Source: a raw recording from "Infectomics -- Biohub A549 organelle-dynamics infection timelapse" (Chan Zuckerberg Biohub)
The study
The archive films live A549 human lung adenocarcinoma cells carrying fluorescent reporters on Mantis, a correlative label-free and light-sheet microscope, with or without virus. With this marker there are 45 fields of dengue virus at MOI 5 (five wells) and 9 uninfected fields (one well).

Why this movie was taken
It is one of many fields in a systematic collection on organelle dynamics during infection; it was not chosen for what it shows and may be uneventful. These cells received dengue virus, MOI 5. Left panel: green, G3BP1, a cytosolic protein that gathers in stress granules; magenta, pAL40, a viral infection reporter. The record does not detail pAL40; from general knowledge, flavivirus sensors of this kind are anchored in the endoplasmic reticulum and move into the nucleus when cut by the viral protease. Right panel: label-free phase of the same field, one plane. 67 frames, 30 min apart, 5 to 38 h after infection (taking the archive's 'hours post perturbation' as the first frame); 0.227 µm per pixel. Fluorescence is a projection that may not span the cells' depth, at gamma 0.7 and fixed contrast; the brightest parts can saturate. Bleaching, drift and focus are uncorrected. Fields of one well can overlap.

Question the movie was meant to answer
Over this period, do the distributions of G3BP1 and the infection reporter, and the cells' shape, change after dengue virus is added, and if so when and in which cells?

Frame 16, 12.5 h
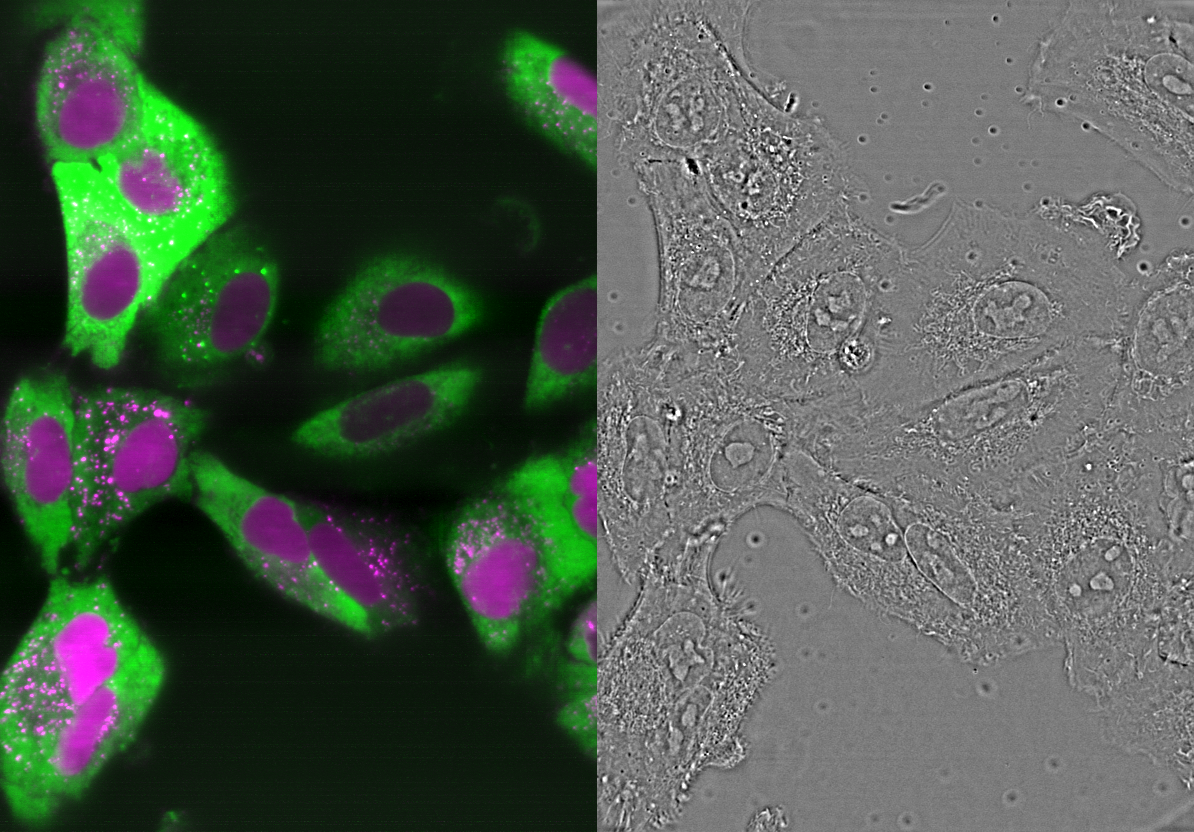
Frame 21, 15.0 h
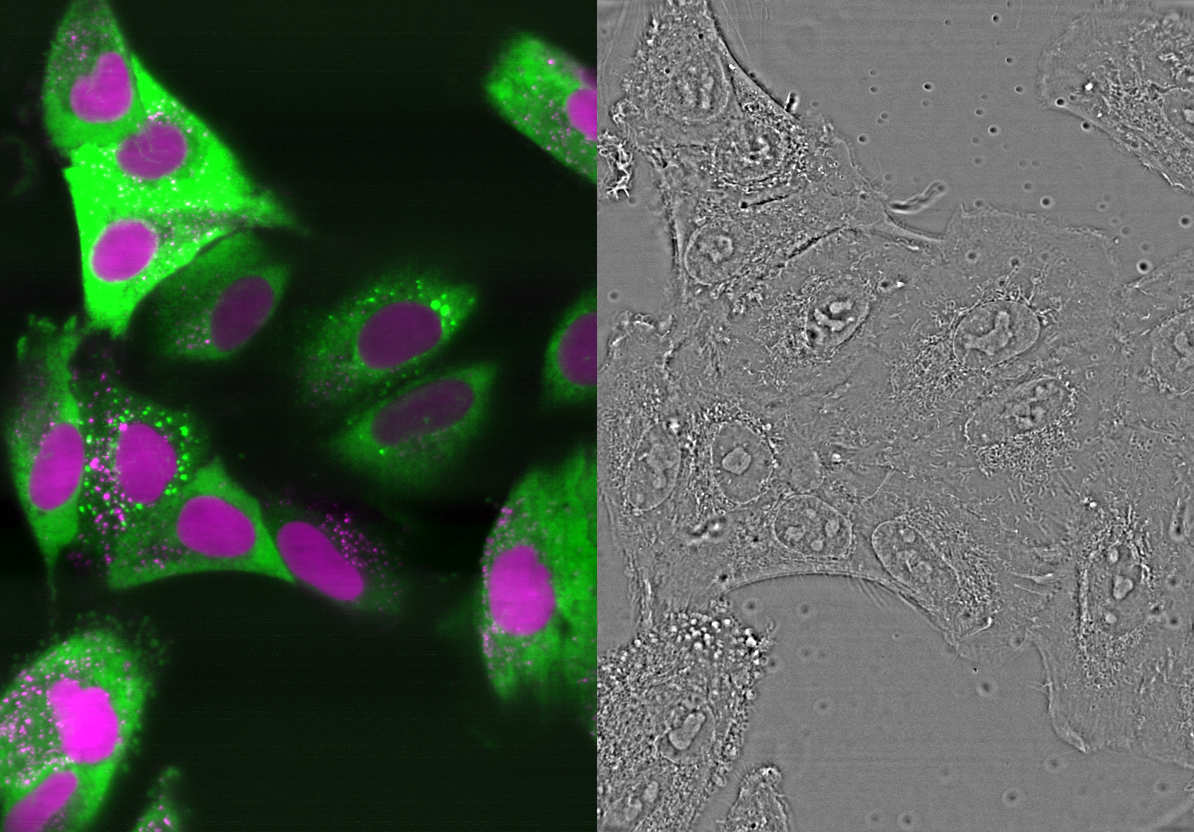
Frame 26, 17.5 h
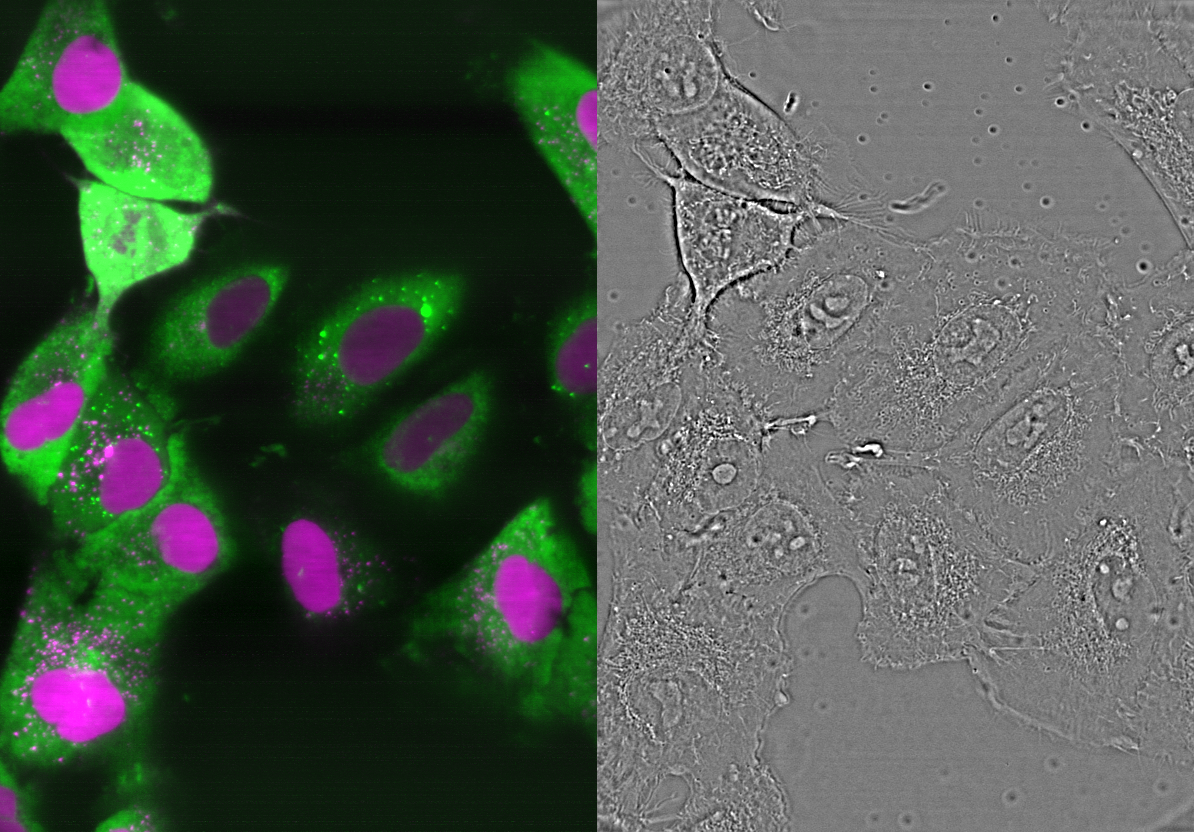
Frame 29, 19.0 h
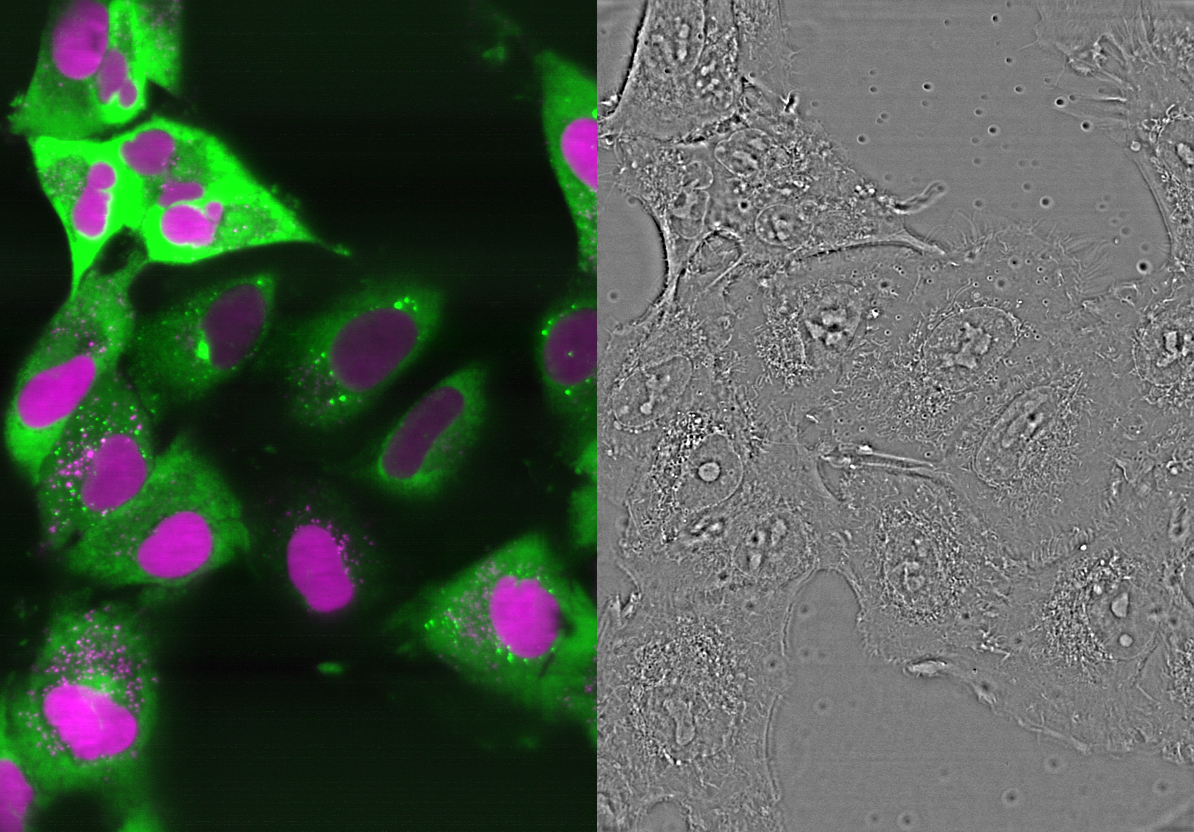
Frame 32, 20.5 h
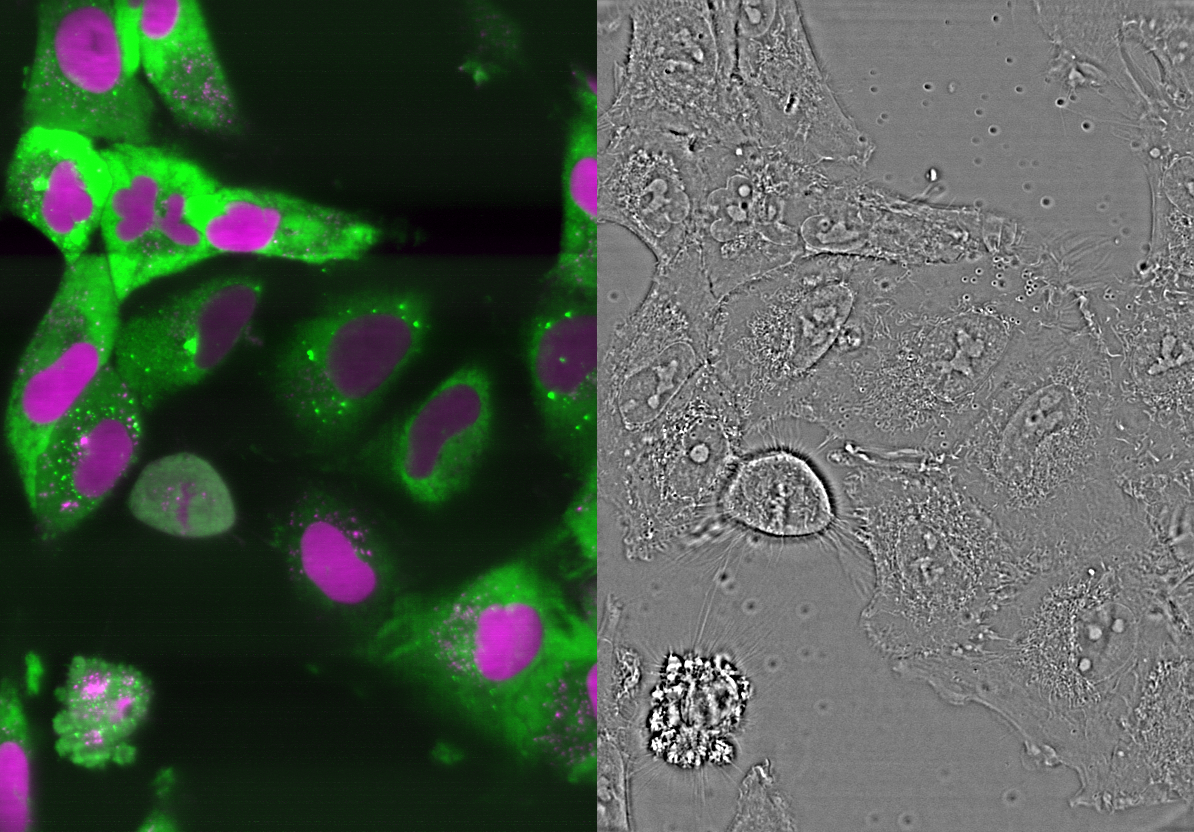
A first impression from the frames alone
Cells that hold stress granules for hours lose nuclear pAL40, while granule-poor neighbours keep it. Seen: in the modest expresser, the upper central cell and the coarse-puncta cell, nuclear pAL40 rises to about 13-15 h. It then dims over the hours when they carry G3BP1 foci, and the upper central nucleus is nearly dark by 28 h. Adjacent cells with mostly diffuse G3BP1 stay bright to saturated under the same light. The top cell, granular from about 25 h, also looks dimmer by 36-37 h. This goes beyond granules being uncoupled from reporter release: brief granules, as in the small bright expresser, leave the nucleus bright, whereas long ones go with decline. Known: stress granules accompany stalled translation, and reporter and viral protease both need translation. Inference: a lasting stall may starve the cell of reporter, protease or both, so the reporter would under-read the most strongly responding cells. Low expression, dilution, bleaching and focus are rivals.

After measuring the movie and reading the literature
Infection signal fades in most dengue cells
After the dengue reporter entered the nucleus it faded in 55 of the 57 cell tracks we could follow past their brightest point, whether or not they held G3BP1 granules, with only a weak tendency to fade faster where granules were more prominent.

First, what came out against the finding. The reported contrast, granule-holding cells losing nuclear reporter while granule-poor neighbours keep it, is not there in the cells that can be measured. In five dengue fields, 55 of 57 tracks followed past their maximum decline, median -0.040 per hour. Fitting from the maximum favours decline, so I checked a fixed time window: of 44 tracks, the median kept 0.70 and at least three quarters fell, though some rose. All 8 tracks almost free of foci faded over about 12 h, to a median near 0.67; 9 with foci most of the time reached about 0.58, with wide overlap. Saturated nuclei, which look constant, could not be judged.

What holds: the named cells do fade. The upper central nucleus goes from 17 to 5% of full scale, the modest expresser 14 to 6, the coarse-puncta cell 47 to 18, with foci visible. The uninfected field opened shows no nuclear release.

A weak graded link survives. Tracks with more G3BP1 signal in foci fade faster (rho -0.34, n=57; partial -0.38). It is carried by the field that prompted the idea (-0.71, n=10); the other four give -0.22, p 0.14, each with the same sign and none significant. Number of foci shows nothing. The foci measure also fires in 15% of uninfected objects, so a real link could be diluted.

Timing does not decide the cause. At onset of sustained foci, slope change relative to clock-matched foci-poor tracks splits 11 steeper to 11 shallower. The peak comes first in 17 of 24 events, but the detector misses early bursts, and in the named cells foci appear near or before the peak. After onset, 20 of 23 events fade faster than clock-matched tracks, which a stall or a later infection stage would both explain.

The simplest account, which is inferred, is falling resupply plus turnover and bleaching: dengue represses host translation in A549 cells independently of granules (PMC5225315), and the uninfected field loses about 41% of its reporter signal. Translation, protease and reporter half-life were not measured.

Could the data handling produce it? Uncorrected bleaching contributes to the decline; a projection missing part of the nucleus could too; gamma was undone and a stage shift corrected. Bleaching common to all cells would not by itself produce a link with foci.

The nearest sensor study (PMC9640912) followed about 20 h and describes a rising signal; I found no report of the later decline. The modest lesson is that late nuclear brightness is not a simple measure of infection.

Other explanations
1. A lasting granule-linked stall speeds reporter loss (about 25%). For: partial rho -0.38; 20 of 23 events steeper after onset than clock-matched tracks; within-cell windows rho -0.16, p 0.03 (175 overlapping windows, so optimistic); the upper central cell turns down around foci onset while its equally dim foci-poor neighbour rises, then falls after gaining foci. Against: 11 to 11 split in slope change; 0 of 4 other movies significant; foci-poor tracks also fall. Needed and not possible here: puromycin labelling, ISRIB or PKR knockout.
2. Bleaching alone (about 10%). For: the uninfected field's mean reporter falls 14.8 to 8.7 and G3BP1 35 to 21 over 33 h, roughly -0.016/h for the reporter. Against: the infected post-peak median is -0.040/h, though peak selection inflates that, and some nuclei rise while neighbours fall. The uninfected cells keep making reporter, so this is only a partial bleaching estimate.
3. Dilution, swelling, depth or focus (about 5%). Area x intensity also falls and correlates with foci (rho -0.39); nuclear outlines stay sharp. A projection not spanning the nucleus could still lose signal as cells change height.
4. Low starting expression as sole cause (about 5%). It makes dim cells look 'nearly dark' and bright ones 'kept', but peak does not predict slope (rho -0.08).

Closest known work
PMC9640912 (opened in passages), the nearest: FlavER, an ER-anchored, protease-released nuclear reporter in dengue-infected U2OS cells; translocation from about 8 h. Same principle and similar onset. Differs: about 20 h of imaging, signal described as increasing throughout, no G3BP1. Left as new: the later decline, and a weak link with granules.
PMC5225315 (opened in passages): dengue and Zika repress host translation, also in A549, uncoupled from stress granules and eIF2alpha. Explains loss of resupply without granules; differs: reports granule suppression, whereas foci form here, and tracks no reporter.
PMC8857493 (opening only): Japanese encephalitis virus uses VCP-NPL4 to disassemble granules; no reporter kinetics.
PMC5344523 (opening only): West Nile-infected cells resist arsenite granules; no reporter.
PMC5697845 (opening only): another dengue NS3 protease sensor, for titration.

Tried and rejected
A check gave no output; a check broke tracks at the frame 40-41 stage shift; both were redone with drift correction. A check failed on syntax and was replaced by a check. The onset test printed NaN medians at the 5% threshold; its medians and counts were recomputed by hand from the listed events in a check, and on rechecking my first draft's 9 steeper/12 shallower was wrong: it is 11/11. The printed p values for that threshold are not relied on. Only five other movies could be opened, so 40 of the 45 dengue fields, and stage-matched controls, remain untested. I withdrew the draft's statement that timing argues firmly against granules, because the detector is biased towards late onsets.

